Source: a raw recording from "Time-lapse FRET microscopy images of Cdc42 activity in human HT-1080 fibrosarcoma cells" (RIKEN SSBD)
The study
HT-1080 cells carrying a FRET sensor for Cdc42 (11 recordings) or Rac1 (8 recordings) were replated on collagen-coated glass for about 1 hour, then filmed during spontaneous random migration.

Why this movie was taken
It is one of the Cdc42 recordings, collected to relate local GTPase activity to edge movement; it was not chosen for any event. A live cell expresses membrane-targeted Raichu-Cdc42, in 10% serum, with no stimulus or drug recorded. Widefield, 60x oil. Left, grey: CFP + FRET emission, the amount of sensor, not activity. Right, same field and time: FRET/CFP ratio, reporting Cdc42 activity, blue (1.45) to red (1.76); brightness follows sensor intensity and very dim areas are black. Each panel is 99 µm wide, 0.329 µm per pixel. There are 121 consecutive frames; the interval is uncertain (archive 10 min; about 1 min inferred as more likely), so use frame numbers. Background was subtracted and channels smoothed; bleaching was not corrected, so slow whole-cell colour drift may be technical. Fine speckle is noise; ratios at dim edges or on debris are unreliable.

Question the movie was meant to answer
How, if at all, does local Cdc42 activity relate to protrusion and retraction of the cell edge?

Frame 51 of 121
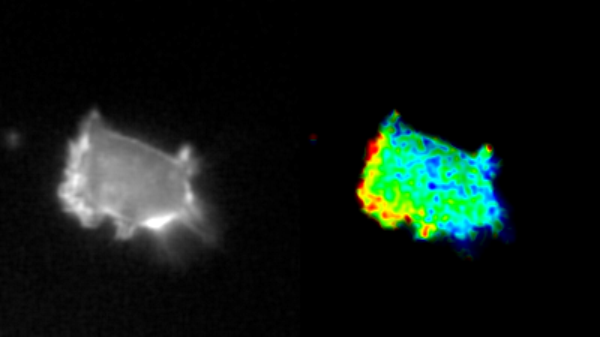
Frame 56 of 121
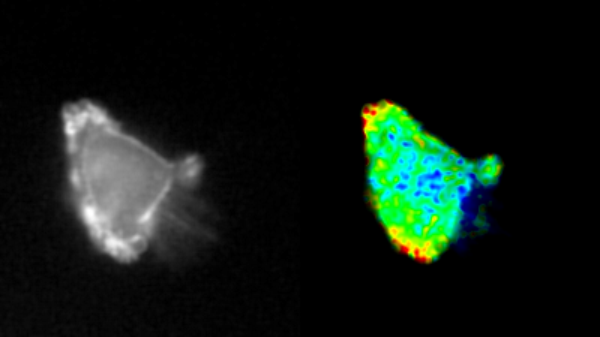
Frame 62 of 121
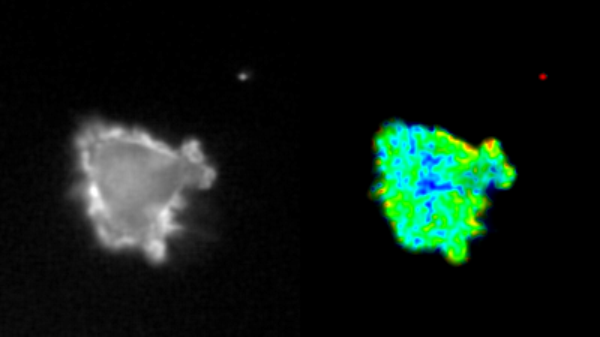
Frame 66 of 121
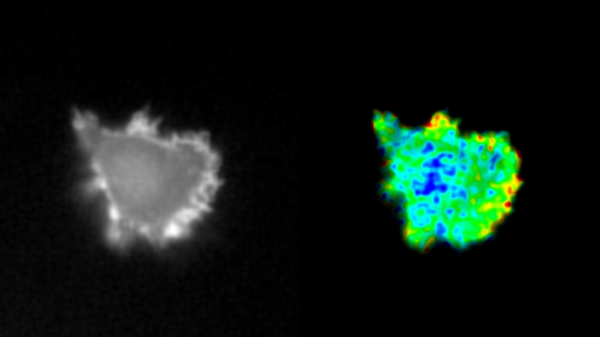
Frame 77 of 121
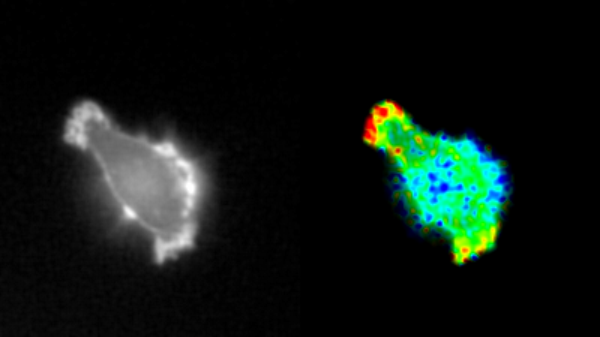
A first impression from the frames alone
Active fronts repeatedly go quiet in the middle while activity survives or reappears at both ends. Seen: a continuous Cdc42-active front loses activity first in its middle on three occasions. At frames 51-56 the flank front becomes an active upper tip and an active lower lobe. At frames 82-89 the tip of the cap cools while both shoulders just behind it become active. At frame 86 the two shoulders flank a quiet tip. At frames 93-96 the band breaks into an active cap corner and an active lower knob. The notes describe each event separately, and treat the second mainly as one patch sliding. Established: excitable signalling models can produce a refractory zone behind a spreading wave, and pseudopod splitting occurs in other motile cells. Inference: the longest-active part of a front may build up a slow local inhibitor, such as a GAP or tension feedback, so activity moves outward and the front splits. This would explain sliding, twin fronts and lost commitment with one rule, instead of global competition for GEFs. The alternative is chance, because only three cases were picked by eye.

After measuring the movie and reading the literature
Cdc42-active cell fronts split and spread sideways
In one crawling cancer cell, two of three examined patches of active Cdc42 at the cell edge went quiet in the middle while activity moved outward to both sides, and similar splits occur in three other cells, but what switches the middle off was not tested.

First, what limits this report: the split-over-merge bias fails one of its three counting methods, and no test of cause was possible.

Two of the three events are genuine front divisions. At frames 49-56 one active flank, hot in the middle and quiet at both ends, becomes a quiet middle with two hot ends. The middle drops from 1.71 to 1.56-1.59 while both ends rise from about 1.54 to about 1.70, at every band depth tried, against noise near 0.017. At frames 92-97 the middle falls, the lower arm strengthens and an upper corner becomes newly active. At frames 82-89 the whole cap nearly cools before two shoulders rise. That is replacement, not splitting.

Splits lasting three frames occur in four of four Cdc42 cells. Whether they outnumber merges depends on the method: 19 to 6 in edge-marker kymographs, but 11 to 10 in lab-angle kymographs, where only this cell shows an excess. A count in the image plane gives 23 to 12, fading to 7 to 6 at five frames under the same setting. Marker re-spacing could inflate the first and angle folding could deflate the second. Within large fronts, loss from the ends exceeds loss from the middle in all four cells, so splitting is one fate among several.

Why does the middle go quiet? One visible order is that edge movement leads the ratio, by about 1.5 frames in three cells and 0.5 in cell06. In 16 of 19 splits the middle had lost at least half its speed by the last frame before the gap, though it was actually retracting in only nine (counted). Because splits were picked by ratio, that count favours speed leading. The inferred account is that protrusion spreads sideways and Cdc42 follows, in line with the source paper and its predecessor.

The reader's idea, that the longest-active membrane shuts first, is neither established nor excluded. Split points tend to be older than their fronts, and activity age predicts shutdown better than edge speed in three of four cells. In cell04 the age hazard exceeds both surrogates and reversed time. But elsewhere it is no stronger forward than backward, and within-front age order is at surrogate level in two cells in marker coordinates. Patches of roughly fixed duration would look similar.

A local-inhibitor precedent exists: Rac feedback in HL-60 fronts. What remains new is small: a description of Cdc42 fronts dividing from the middle, in four cells. The other seven Cdc42 and eight Rac1 recordings would decide whether any bias is real.

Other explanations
1. Slow local inhibitor, longest-active membrane shuts first (about 0.25). For: split-point age percentile 0.62 vs surrogate 0.56 (p 0.10, n = 19) in marker kymographs and 0.71 vs 0.57 (0 of 50 surrogates as high, n = 11) in angle kymographs. Within-front AUC in main 0.65 vs 0.53±0.05 (marker) and 0.62 vs 0.51±0.07 (angle); cell01 angle 0.67 vs 0.56±0.05. In cell04 the age hazard exceeds both surrogates and reversed time (angle 1.45 vs 0.92±0.14 and 0.97; marker 1.33 vs 0.91±0.15 and 1.07). Against: within-front AUC in cell04 and cell06 is at surrogate level in marker coordinates (0.52, 0.50); the age hazard is no greater forward than reversed in cell01 and cell06 and about equal in main; onset-offset correlations lie mostly within the surrogate range; reversed AUC is nearly as high in the angle data. So forward-specific support is found in parts of some cells, not in all four.
2. Fragmentation of fading patches at the threshold (probably part of the excess). For: most 2D asymmetry is lost at 5 frames. Does not explain events 1 and 3, whose ends rise.
3. Chance or eye selection (about 0.1). For: few events, lab-angle counts null outside main. Against: marker and 2D counts.
4. Artefact (about 0.1). Markers are re-spaced as the edge grows, which can push arms apart and could account for part of the marker-only excess. Angle projection can fold concave edges and hide splits. Widefield imaging mixes ruffles and thickness; ratio correlates with brightness (r 0.50-0.64). Ratio was recovered from clipped display colours. Against for events 1 and 3: visible in raw frames; event 1 holds at all band depths. Bleach drift was removed by frame means; no repeated frames; every frame was kept.

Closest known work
Nearest: PMC4669460 (passages opened): same cell line and sensor, probably the same dataset; lateral propagation of protrusion and edge movement preceding activity. Left as new: only the description of an active Cdc42 front dividing from its middle, and a split-over-merge count that is not robust to method.
PMC2573959 (passages opened): HT-1080, Cdc42/Rac1, 1-min imaging (stated for the Rac1 example), morphological change precedes activity by 6-8 min. Same order; longer lead; no splitting found.
PMC10553818 (passages opened): HL-60 optogenetics shows local Rac-dependent negative feedback at the front, proposes "peripheral attention" (edges of the front possibly less inhibited than its centre), and cites pseudopod-splitting models with local inhibition. Nearly the first reader's mechanism; differs in GTPase, cell type and being causal.
PMC6413885 (passages opened): excitable cortical waves with refractory periods and annihilation in Dictyostelium. Same class of mechanism.
PMC7380942 (passages opened): Rac1/RhoA waves from front to rear, not lateral Cdc42 splitting.
PMC4766498, PMC8942371, PMC10724141 (search abstracts only, not opened): edge-linked GTPase dynamics.

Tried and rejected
Peak-triggered averages with a fork index: future-versus-past asymmetry significant only in angle coordinates for cell01 (p 0.04) and cell04 (p 0.03); absent in main (p 0.16, 0.21) and opposite in sign in cell06. Local-maximum tracking of arms failed because lower tracks jumped to the upper arm; not used. Onset-offset correlation: not clearly above surrogates. Refutation criterion met in part: within large fronts more active positions were lost from the ends than the interior in 4 of 4 cells (main 174 vs 51; cell01 350 vs 101; cell04 285 vs 55; cell06 275 vs 39), though edge positions flicker more readily at a threshold.

